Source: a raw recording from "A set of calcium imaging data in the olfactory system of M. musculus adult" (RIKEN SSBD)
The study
Two-photon GCaMP calcium imaging in living adult mice of olfactory sensory neurons (OSNs; cell bodies in the epithelium, axon terminals in the bulb) and of mitral/tufted cell dendrites in glomeruli, during controlled nasal airflow and odor presentation. Across the collection, airflow rate, odor, odor dilution, and periodic versus continuous airflow are varied.

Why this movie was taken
It is one trial of an airflow-rate series (200, 100 and 50 in the same field, anterior3); this is trial 1, rate 200 (probably mL/min). It shows OSN axon terminals in olfactory bulb glomeruli; the GCaMP variant is not recorded. Both panels show the same 509 x 509 µm field, 1.99 µm per pixel. Left: fluorescence in gray, fixed contrast. Right: dF/F against the mean of 0-9 s, blurred by 4 µm: black no change, red +12%, yellow +32%, white +60% or more, blue -10%, cyan -20%. There are 104 frames, 0.429 s apart (3-frame running mean), covering 0.0-44.2 s of a 45 s recording. Stimulus times are not recorded; onset near 13 s is only inferred from sampled trials of the series, and the offset is not given. There is no motion or bleaching correction. The scan is too slow to resolve sniffs, so fast flicker or banding may be aliasing; the fixed scale can clip strong signals.

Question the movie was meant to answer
Does calcium in OSN axon terminals change during nasal airflow at this rate and, if so, where, when and in which direction?

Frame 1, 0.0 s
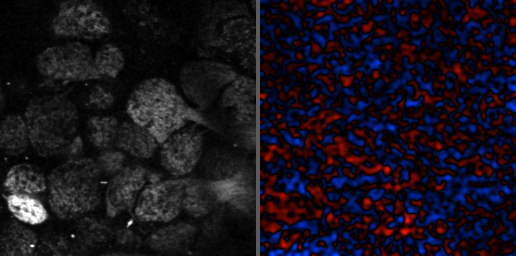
The olfactory sensory neurons send their axons from the nasal epithelium into the bulb, where they end in the rounded tufts seen here, the glomeruli, mostly about 60-120 µm across. In mice generally, each glomerulus collects axons from neurons expressing one odorant receptor, so each works as a separate input channel. Several taper into fibre-like tails, and a diffuse bright band reaches one lower cluster; these are probably incoming axon bundles of the nerve layer. The dark gaps between glomeruli probably hold unlabelled juxtaglomerular cells and vessels.

Spikes open calcium channels in the terminals, and the calcium both triggers glutamate release onto mitral and tufted dendrites and brightens GCaMP. Many sensory neurons are also known to respond to air pressure, so airflow alone could drive some channels, while GABA and dopamine from local interneurons can damp terminal calcium. The trial asks which glomeruli do this at rate 200.

For now the terminals are at baseline: dF/F is a fine mottle of small rises and falls, with only faint broader patches and no glomerulus filled as a unit. One small glomerulus is far brighter than its neighbours, but resting brightness mixes GCaMP level, axon density and resting calcium, so it does not show activity.

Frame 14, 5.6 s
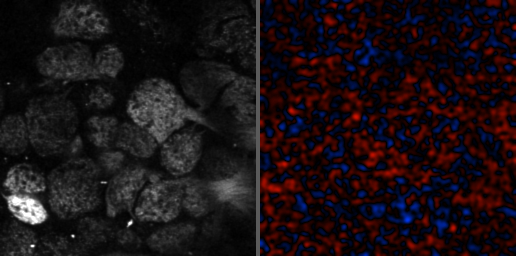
The sensory terminals stay at rest through these first seconds: no glomerulus rises or falls as a unit, so no receptor channel has been clearly recruited. At 4.7 and 5.6 s dF/F leans slightly positive over much of the field, but this weak shift crosses glomerular borders and the gaps between them, whereas an input driven by one receptor type should fill its own glomerulus and stop at its edge.

The broader patches tend to form bands that change place from one moment to the next. Breathing could probably cause this, either through slight tissue movement or through weak calcium changes shared by many terminals and sampled line by line; these frames cannot separate the two. Since this period is part of the 0-9 s reference, the small lean is best read as baseline variation. A real airflow response would have to be larger, last longer and follow glomerular outlines.

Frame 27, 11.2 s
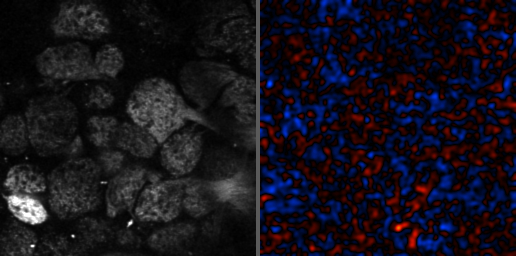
The sensory terminals have still not produced a clear response: no glomerulus fills with a sustained rise through 11.2 s, which fits an airflow onset later than this. The weak positive lean seen at 5.6 s is gone by 7.3 s, when much of the field sits slightly below reference, and by 11.2 s rises and falls are mixed again. This reversal supports reading the lean as baseline drift rather than recruitment.

The dip looks more even over the large tailed glomerulus at 7.3 s and over the brightest small one around 8.6-9.4 s. Their strong resting signal lowers the noise, so a small shared fall may simply show better there; channel-specific inhibition is not needed to explain it.

Patchy rises recur around the lower glomerular cluster from 8.6 s. At 11.2 s they form fragments that reach the dim tissue below it instead of filling one glomerulus, so slight tissue movement is more likely than receptor-driven calcium entry.

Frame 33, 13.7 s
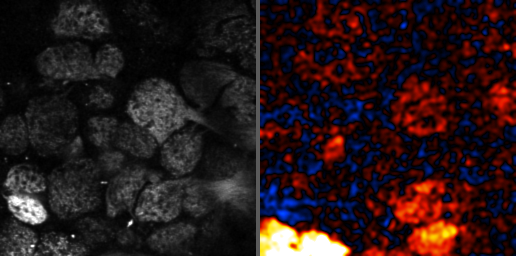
Sensory axons in a subset of glomeruli are now taking up calcium, the first clear recruitment of the trial. Little changes through 12.9 s. At 13.3 s two dim neighbouring glomeruli at the lower left edge rise together, and by 13.7 s both exceed the +60% ceiling over much of their area and visibly brighten in raw fluorescence. The lowest glomerulus averages nearly +20%, the main lower-cluster one and the wedge of terminals beside the large left glomerulus about +10%, and the large tailed and right-edge ones only +5 to +7%. Their apparent delay may reflect smaller signals, line-by-line scanning and the running mean.

These rises largely follow glomerular outlines, unlike the earlier fragments, so spike-driven calcium entry fits better than movement. The timing matches the inferred airflow onset, and the same glomeruli begin at the same moment in one companion trial each at rates 100 and 50, so chance firing is unlikely. Unequal responses suggest that receptor-defined channels differ in sensitivity, probably to pressure, although trace odor in the air remains possible. In earlier work airflow drove OSN axons in about half of glomeruli, with amplitudes that varied between them (reviewed in PMC13116878). The brightest resting glomerulus does not join in; the weak fall around it resembles earlier baseline dips, so inhibition is not established.

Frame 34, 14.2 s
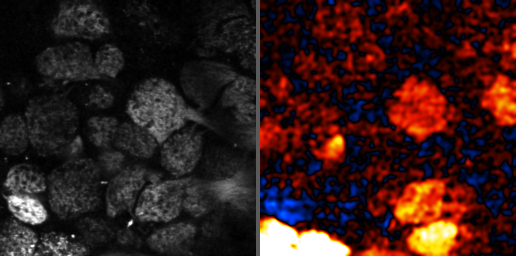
The recruited sensory terminals keep gaining calcium as spikes continue to arrive. The large tailed glomerulus now fills almost evenly at about +12%, the right-edge glomerulus and the main lower-cluster one average nearly +20%, and the lowest one averages about +40%. The wedge of terminals beside the large left glomerulus climbs to about +27%. The lower-left pair is above the dF/F ceiling, but its raw fluorescence is still rising steeply, so calcium entry there continues well beyond what dF/F can show.

The rises stop sharply at glomerular borders: the glomerulus just below the tailed one stays mottled near baseline, which further weakens a movement explanation. The tail also shows little change, probably because calcium channels concentrate in terminals rather than axon shafts. The running mean stretches the onset, so the climb rate is uncertain.

The weak fall persists around the brightest resting glomerulus. Inhibition is possible, but the fall extends past its outline, so drift or movement remains plausible.

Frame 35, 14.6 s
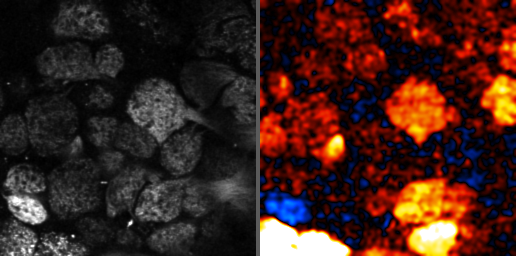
Calcium is still building in the recruited sensory terminals, so spikes are probably arriving faster than the terminals clear calcium. The large tailed glomerulus averages about +19%, the right-edge and main lower-cluster glomeruli about +27%, and the lowest one exceeds the display ceiling across about a third of its area. The wedge of terminals averages nearly +40%, with more at its core. Weaker channels are emerging too: the small left-edge glomerulus reaches about +13%, the large one beside the wedge about +7%, and a small spot above it, dim terminals along the top of the field and a patch above the right-edge glomerulus gain about +10 to +15%. This graded spread fits receptor channels with different sensitivities to the same stimulus. Several other glomeruli, including the oval one below the tailed glomerulus, stay at rest.

The brightest resting glomerulus falls further, to about -10%, and the fall now largely matches its outline, so my earlier preference for drift or movement weakens. Its terminals probably lose resting calcium, through interneuron inhibition or reduced spontaneous firing of its own sensory neurons; the movie cannot separate these, and a small focus shift remains possible.

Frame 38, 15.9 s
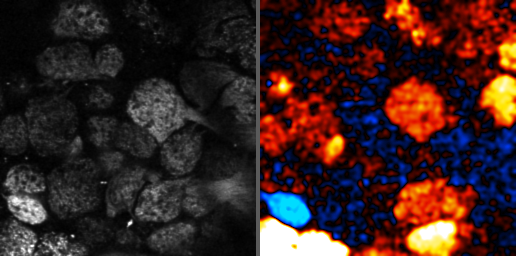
The recruited sensory channels now diverge: some lose calcium while others keep gaining it, and suppression deepens in one. The large tailed glomerulus slips from about +20% to +16%, and the main lower-cluster one drops from about +27% to +15%. The right-edge glomerulus instead climbs from about +28% to nearly +40%, and the spot above the large left glomerulus and the dim terminals along the top of the field also strengthen. Fluorescence between glomeruli falls by only a percent or two, too little to explain these losses. Sensory neurons with different adaptation rates, or interneurons damping some terminals more than others, could produce this split. In raw fluorescence the lower-left pair has stopped climbing and its right-hand member begins to ease, although dF/F hides this above its ceiling.

The brightest resting glomerulus falls steadily to about -20%, the display limit. The fall is even and sharply bounded, while the bright glomerulus touching it stays near baseline. This makes a focus shift less likely and favours real calcium loss, perhaps because these terminals were tonically active before airflow. Presynaptic inhibition and reduced firing in the nose remain indistinguishable here.

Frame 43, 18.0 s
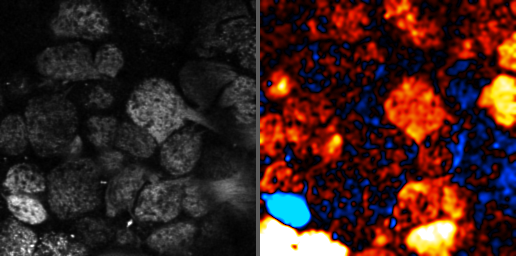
Many recruited sensory axons have settled into a sustained response, with spike-driven calcium entry probably close to balancing clearance. The right-edge glomerulus holds near +40%, and the large tailed one stays near +15%, so its earlier loss looks like a brief relaxation from the first peak. The wedge beside the large left glomerulus weakens from about +31% to +23%, and raw fluorescence shows the lower-left pair sagging above the dF/F ceiling, so adaptation or presynaptic damping probably continues in these strongly driven channels. The brightest resting glomerulus is held at the -20% dF/F limit, but its raw fluorescence keeps falling, to about -27%, so these terminals are still losing calcium.

The centre of the main lower-cluster glomerulus falls to about +6% while its upper part holds near +20%. A small separate glomerulus on its right keeps its own rise of about +20%, so that difference lies between two receptor channels. Within the main one, different axon groups could respond unequally, but a slow sideways tissue shift of about 0.6 µm has begun since 15.9 s: the tailed glomerulus gains at its lower tip, while a thin negative strip sharpens along the right border of the glomerulus below. That neighbour's faint new rise, and the patchy one in the glomerulus touching the suppressed one, are therefore uncertain recruitment.

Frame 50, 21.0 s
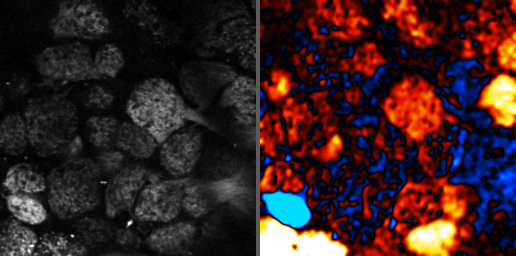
The sensory channels keep diverging during sustained drive: some sag, others still climb, and the suppressed one keeps losing calcium. The main lower-cluster glomerulus falls from about +13% to +7%, the large tailed one eases to about +13%, and raw fluorescence in the right-hand member of the lower-left pair is down to about 60% of its peak rise. Meanwhile the right-edge glomerulus gains slightly, from about +40% to +45%. The lowest glomerulus stays high, and the small one beside the main lower-cluster glomerulus keeps about +20%. Adaptation or presynaptic damping therefore acts on particular channels; a weakening airflow would be expected to lower them all.

The brightest resting glomerulus remains beyond the dF/F limit, and its raw fluorescence reaches about -33%.

A weak fall of 2-4% spreads across the nerve-layer fibres and dim tissue on that side. It ignores glomerular borders, so tissue shift or blood-volume change is likelier than inhibition. It is too small to account for the sag in the main lower-cluster glomerulus.

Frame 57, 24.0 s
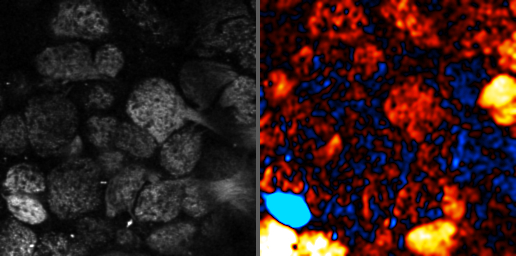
The recruited sensory terminals hold their calcium until about 23.2 s, then several lose it together, so spike-driven entry has dropped below clearance. Just before, the lower part of the right-edge glomerulus was still gaining, to about +40%. By 24.0 s the large tailed glomerulus has slipped from about +13% to +8%, the small one beside the main lower-cluster glomerulus from about +23% to +16%, the lowest from about +47% to +34%, and the lower part of the right-edge one from about +41% to +27%. The right-hand member of the lower-left pair comes down off the display ceiling, and its raw rise has almost halved. The upper part of the right-edge glomerulus has barely changed.

A nearly simultaneous fall across separate receptor channels, including ones that were still climbing, fits a weakening shared drive better than each channel adapting at its own rate. Airflow probably ended about 10 s after the response began; the lower-left pair falls at the same moment in single trials at rates 100 and 50, as expected for a fixed stimulus period. Bleaching explains this poorly because it would not be so abrupt. The suppressed glomerulus stays at the -20% dF/F limit, but its raw fluorescence stops falling at about -35%.

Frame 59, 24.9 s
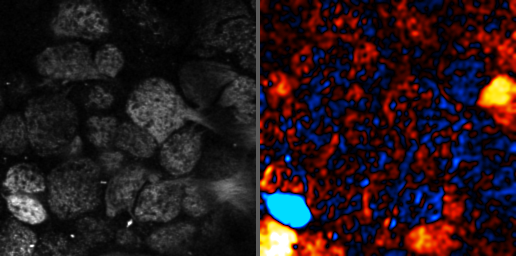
The recruited sensory terminals keep clearing calcium faster than spikes bring it in, so the fall that began near 23.5 s is a real decline in drive, not a brief lull. By 24.9 s the large tailed glomerulus has lost its even rise and is mottled near baseline. The lowest glomerulus is down to about +14%, the right-hand member of the lower-left pair to about +11%, and the lower part of the right-edge glomerulus to about +12%. The left-hand member of the pair empties more slowly, and the upper part of the right-edge glomerulus keeps about +30%. Starting level does not set this order: the right-hand member of the pair was the brightest responder, yet it empties fastest, so channels probably differ in how long their neurons keep firing or how fast their terminals extrude calcium.

The main lower-cluster glomerulus dips about 3% below reference. Lingering presynaptic inhibition or a pause in firing could cause this; unresponsive glomeruli stay near zero, so shared drift explains it poorly.

The suppressed glomerulus is still at the dF/F limit, but its raw fluorescence has turned upward, from about -35% to -28%. Its recovery therefore begins within about a second of the excited channels' fall, as expected if the same stimulus had been suppressing it.

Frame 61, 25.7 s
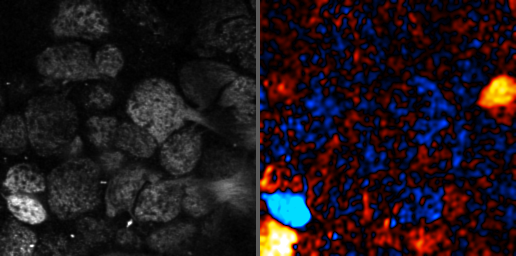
The recruited sensory terminals keep emptying of calcium, and the suppressed channel is refilling, as expected if the drive has ended. The lowest glomerulus fades to about +7%, the small left-edge one reaches baseline, and the right-hand member of the lower-left pair is almost at rest, while its left-hand neighbour still averages about +45%. The right-edge response splits in two: its lower part is down to about +5%, but its upper part still averages about +25%. This suggests two adjoining receptor channels or two axon groups; the neurons feeding the upper part probably keep firing longer, or its terminals clear calcium more slowly.

The brightest resting glomerulus is still near -20% in dF/F, but its upper-left part has just come off the limit, and its raw fluorescence has recovered from about -35% to -22%. This is release from inhibition or returning spontaneous firing.

The large tailed glomerulus now dips about 2% below reference, mainly on its tail side, and the main lower-cluster one stays about 3% low. Unresponsive glomeruli do not dip, so a small undershoot in channels that airflow had excited is possible, although slight drift could shape its one-sidedness.

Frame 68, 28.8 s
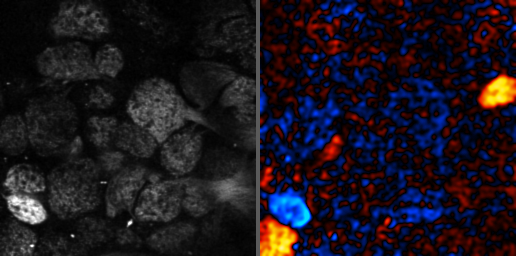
The suppressed channel is clearly refilling while the last strongly driven terminals slowly empty, as expected after airflow ends. The brightest resting glomerulus rises off the display limit in steps, reaching about -13% by 28.8 s, and visibly brightens in raw fluorescence. This argues against bleaching; either waning inhibition or returning spontaneous firing could restore its calcium. Within the lower-left pair only the left-hand member still holds excess calcium, averaging about +26%; the right-hand one and the lower part of the right-edge glomerulus are at baseline, and the lowest glomerulus is close to it. The upper part of the right-edge glomerulus keeps about +25%, so persistent firing or slow clearance remains likely there.

The wedge beside the large left glomerulus had nearly emptied by 25.7 s and rises again, to about +10% by 27.5 s. This may be spontaneous firing or release from presynaptic damping, but a small tissue shift is possible.

The large tailed, main lower-cluster and large left glomeruli, all excited earlier, sit about 2 to 4% below reference. The unresponsive glomeruli between them stay near zero, so a weak post-response undershoot, from paused firing or lingering presynaptic inhibition, fits better than drift. Slight movement may sharpen the band along the lower edge of the main lower-cluster one.

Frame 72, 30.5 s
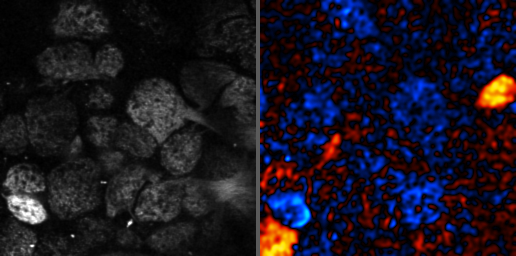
The suppressed channel keeps refilling, while three channels that airflow had excited stay slightly below their resting calcium. The brightest resting glomerulus climbs to about -6% in its interior but stays near -14% along the rim facing the large dim glomerulus beside it. That uneven return fits a slight sideways tissue offset, still about 0.4 µm, on top of real recovery.

The large tailed and main lower-cluster glomeruli dip by about 4 to 5%, now across most of their outlines, and the large left one by about 3%. These dips began soon after the excitation ended, near 25 s, and unresponsive glomeruli stay within about 1% of zero. A pause in spontaneous firing after strong drive, or lingering presynaptic inhibition, is therefore plausible; weak shared drift may add to them.

The upper part of the right-edge glomerulus declines only slowly, averaging about +23%, so continued firing or slow clearance still fits. The left-hand member of the lower-left pair eases from about +26% to +22%, while its neighbour stays at rest. The wedge also holds its rise at about +11%, making a brief fluctuation unlikely.

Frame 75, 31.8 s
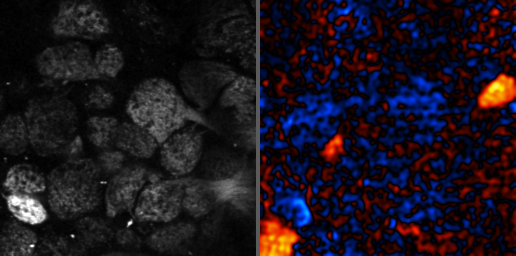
The suppressed channel continues to regain calcium, and two previously excited channels remain slightly below rest. The brightest resting glomerulus is back near baseline on its left side and about -4% in its interior, leaving a crescent of about -11% along its right rim with a thin positive strip just outside. That pairing at a steep brightness edge fits a slight tissue shift on top of real refilling, and the tiny bright spot below the lower cluster shows a similar pair.

The main lower-cluster dip weakens to about -2% and breaks into fragments, strongest along its lower edge, where movement may contribute. The tailed and large left glomeruli stay about 3 to 4% low. A weak band also reaches between those two, so drift or breathing movement adds something, but most unresponsive glomeruli stay near zero. The dips have also outlasted several such passing bands. A pause in firing or lingering inhibition after strong drive therefore remains plausible.

The upper part of the right-edge glomerulus averages about +21%, the left-hand member of the lower-left pair eases to about +20%, and the wedge keeps its rise of about +13% within its own outline, so persistent or renewed firing remains plausible there.

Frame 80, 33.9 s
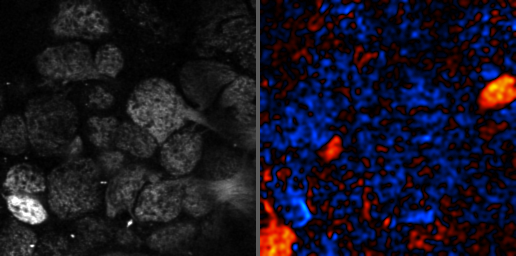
The sensory terminals are mostly back near rest, and only a few channels still hold excess calcium about 10 s after the presumed end of airflow. The left-hand member of the lower-left pair keeps draining slowly, from about +20% to +15%. The upper part of the right-edge glomerulus still averages about +18 to +22%. GCaMP decay alone should not last this long, so those axons probably keep firing or extrude calcium slowly. The wedge beside the large left glomerulus wavers within its outline at about +10 to +13%, fitting renewed firing.

The brightest resting glomerulus pauses in its refilling: its left side is near baseline and its interior about -4%, while the right-rim crescent stays low. A stationary rim favours a lasting slight tissue offset over terminals that remain inhibited.

By 33.5-33.9 s a weak fall of about 2% spreads across many glomeruli and the gaps between them, after a more mixed state at 32.6-33.0 s. It ignores receptor boundaries and includes glomeruli that never responded, so drift or breathing movement is likelier than widespread inhibition.

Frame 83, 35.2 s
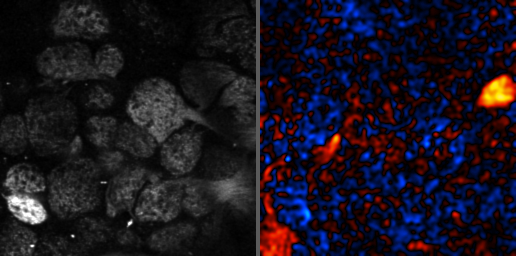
The left-hand member of the lower-left pair keeps emptying while the right-edge axons hold their calcium, so the channels still active after airflow are following separate courses. The former fades from about +15% to +10%, as expected for terminals returning to rest. The upper part of the right-edge glomerulus reads slightly higher than at 33.9 s, about +23% against +18%. Most of that small gain comes as the broad weak fall lifts from the whole field, so it does not show new calcium entry. Continued firing and slow extrusion therefore both remain possible there.

The wedge's rise narrows toward its upper tip, where it strengthens to about +17% while the base weakens. This lopsided change may be slight movement rather than selective axon firing, because the wedge's average hardly changes.

The broad weak fall breaks up within about a second, and patchy rises appear across the central glomeruli and the gaps between them. This quick reversal supports drift or breathing over widespread inhibition. The interior of the suppressed glomerulus stays about 4% low.

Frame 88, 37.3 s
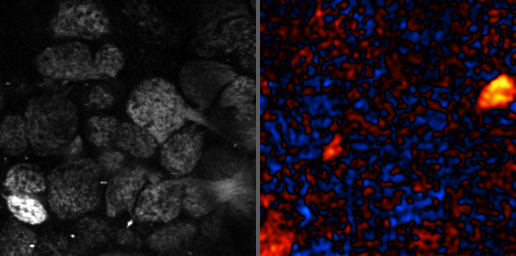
The formerly suppressed channel is now close to its resting calcium. The interior of the brightest resting glomerulus climbs from about -4% to about +1%, and the low right-rim crescent shrinks to a short fragment by 37.3 s, while the positive strip along the opposite side of this glomerulus and the one touching it fades. Opposite edges weakening together fits tissue easing back toward register, with the residual offset now about 0.3 µm. The interior's gain shows that the terminals themselves have also finished refilling, nearly 14 s after the drive ended.

The wedge's rise spreads from its tip back to its base by 36.5 s, averaging about +10 to +12%. Movement therefore probably caused the lopsidedness, but the channel's excess calcium outlasts the shift, favouring continued sensory firing. The upper part of the right-edge glomerulus also holds at about +22%. The left-hand member of the lower-left pair is down to about +8%.

The large tailed glomerulus is back within 1% of its resting level and the large left one is less than 2% below it, so their weak undershoot is ending. The main lower-cluster one still dips along its lower edge, where local movement may contribute.

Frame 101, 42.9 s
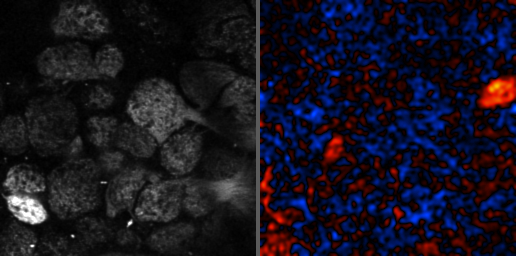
The sensory terminals are mostly at rest, and the last active channels are slowly losing calcium, almost 20 s after the presumed end of airflow. The upper part of the right-edge glomerulus declines gradually from about +22% at 37.3 s to +17% around 40-42 s, then to about +13% at 42.9 s. Its firing is probably waning, or its terminals are finally clearing; much of the field also turns slightly negative at 42.9 s, so shared drift adds to the last step. The left-hand member of the lower-left pair has nearly emptied, to about +5%.

In the brightest resting glomerulus, the low right rim and a positive strip along its left and lower-left edge persist, about as weak on average as at 37.3 s, while its interior stays about 2% above reference. This opposite pairing fits a small sideways offset that has not fully resolved, with the terminals themselves near resting calcium.

The wedge stays elevated at about +8 to +11%; its tip brightens around 40-41 s, then evens out, so movement probably modulates a persistent firing signal.

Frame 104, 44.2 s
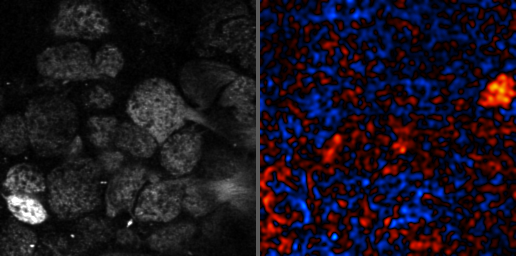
The sensory terminals end the trial mostly at rest, with two channels still carrying excess calcium about 20 s after the presumed end of airflow. The upper part of the right-edge glomerulus stays near +14%, so its slow decline has paused since 42.9 s. The wedge also stays raised, at about +9%, probably through continued sensory firing. The left-hand member of the lower-left pair keeps only patchy traces of its response.

A weak rise builds from 43.8 s around the lower tip of the tailed glomerulus and the oval one beside it, but it belongs to a band crossing borders and gaps, while the main lower-cluster glomerulus below dips. Movement fits better than new recruitment. The brightest resting glomerulus keeps its opposite-signed edges, so its interior is probably near resting calcium.

Overall, a subset of channels gained calcium from about 13.3 s and at least one lost it, with very unequal recovery. The same channels change in the same directions at the same moment in single trials at rates 100 and 50, so the pattern is repeatable; linking it to airflow still rests on inferred timing.

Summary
Each glomerulus gathers the axons of sensory neurons that, in mice generally, share one odorant receptor. Spikes admit calcium into the terminals, triggering glutamate release and brightening GCaMP. The terminals stayed at rest until about 12.9 s. From 13.3 s a subset gained calcium: the lower-left pair passed +60% over most of its area by 13.7 s, the lowest glomerulus averaged nearly +50% by 14.6 s, and the right-edge, main lower-cluster and large tailed glomeruli rose less. Several glomeruli never responded. The brightest resting glomerulus lost calcium instead, passing the -20% display limit by 15.9-16.3 s; its raw fluorescence fell on to about -35% by 23.6 s. During the sustained phase channels diverged: the main lower-cluster glomerulus, the wedge beside the large left one and the lower-left pair sagged, while the right-edge one climbed. Near 23.5 s excited channels fell together and the suppressed one began to refill within a second, so a shared drive probably ended. The tailed glomerulus was near baseline by 24.9 s, the right-hand member of the lower-left pair by 25.7 s and the lowest by 28.8 s. The left-hand member drained over the remaining trial, and the suppressed glomerulus was back near rest by 37.3 s. The upper part of the right-edge glomerulus (about +14%) and the wedge (about +9%) were still raised at 44.2 s. A sideways tissue shift below 1 µm complicates weak, late changes.

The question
The movie answers this largely. Terminal calcium clearly changes, in both directions, and by glomerulus: comparing 0.0 s with 14.6 s shows rises that fill several outlines and a fall in one. The 24.9 s frame shows most rises fading while that fall persists, and 31.8 and 44.2 s show incomplete recovery. Onset at 13.3 s and the shared decline near 23.5 s fit a roughly 10 s airflow period. Single trials at rates 100 and 50 show the same responders, the same suppressed glomerulus and the same onset, with the lower-left pair also falling near 23.5 s, so the pattern repeats. At those lower rates many responses faded within a few seconds, which suggests that stronger flow sustains them, but one trial per rate cannot establish this. Stimulus times are unrecorded, so causation is inferred, and pressure sensing cannot be separated from trace odor. The dF/F display clips the largest rises and the deepest fall; raw fluorescence shows their course.

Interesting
1. The suppressed glomerulus lies next to the strongly excited lower-left pair and is suppressed at all three rates. Lateral presynaptic inhibition could link them, but GABA-B damping of sensory terminals is thought to act mostly within a glomerulus (PMC7335155), so reduced tonic firing of its own sensory neurons is at least as likely. I am confident of the suppression, not of its cause. Blocking GABA-B and D2 receptors locally while imaging the same neurons' cell bodies in the nose would separate these.

2. The right-edge response split after airflow: its lower part climbed until 23.2 s and was nearly empty by 25.7 s, but its upper part persisted to 44.2 s. Two adjoining channels, or unequal axon groups, may differ in persistence; the upper part also stays raised in both other trials. The persistence is clear; the division is moderately certain. Receptor-tagged axons, a z-stack and longer recordings would test it.

3. The tailed, main lower-cluster and large left glomeruli dipped about 2-5% below rest after excitation, while unresponsive ones did not. In the main lower-cluster glomerulus a deeper dip appears during the presumed airflow period at rates 100 and 50, so a real undershoot is likely there and less certain in the others. A pause in spontaneous firing or lingering presynaptic inhibition could cause it. The wedge instead rose again after 25.7 s. Repeated trials with varied airflow duration, motion correction and a calcium-insensitive reference fluorophore would help.

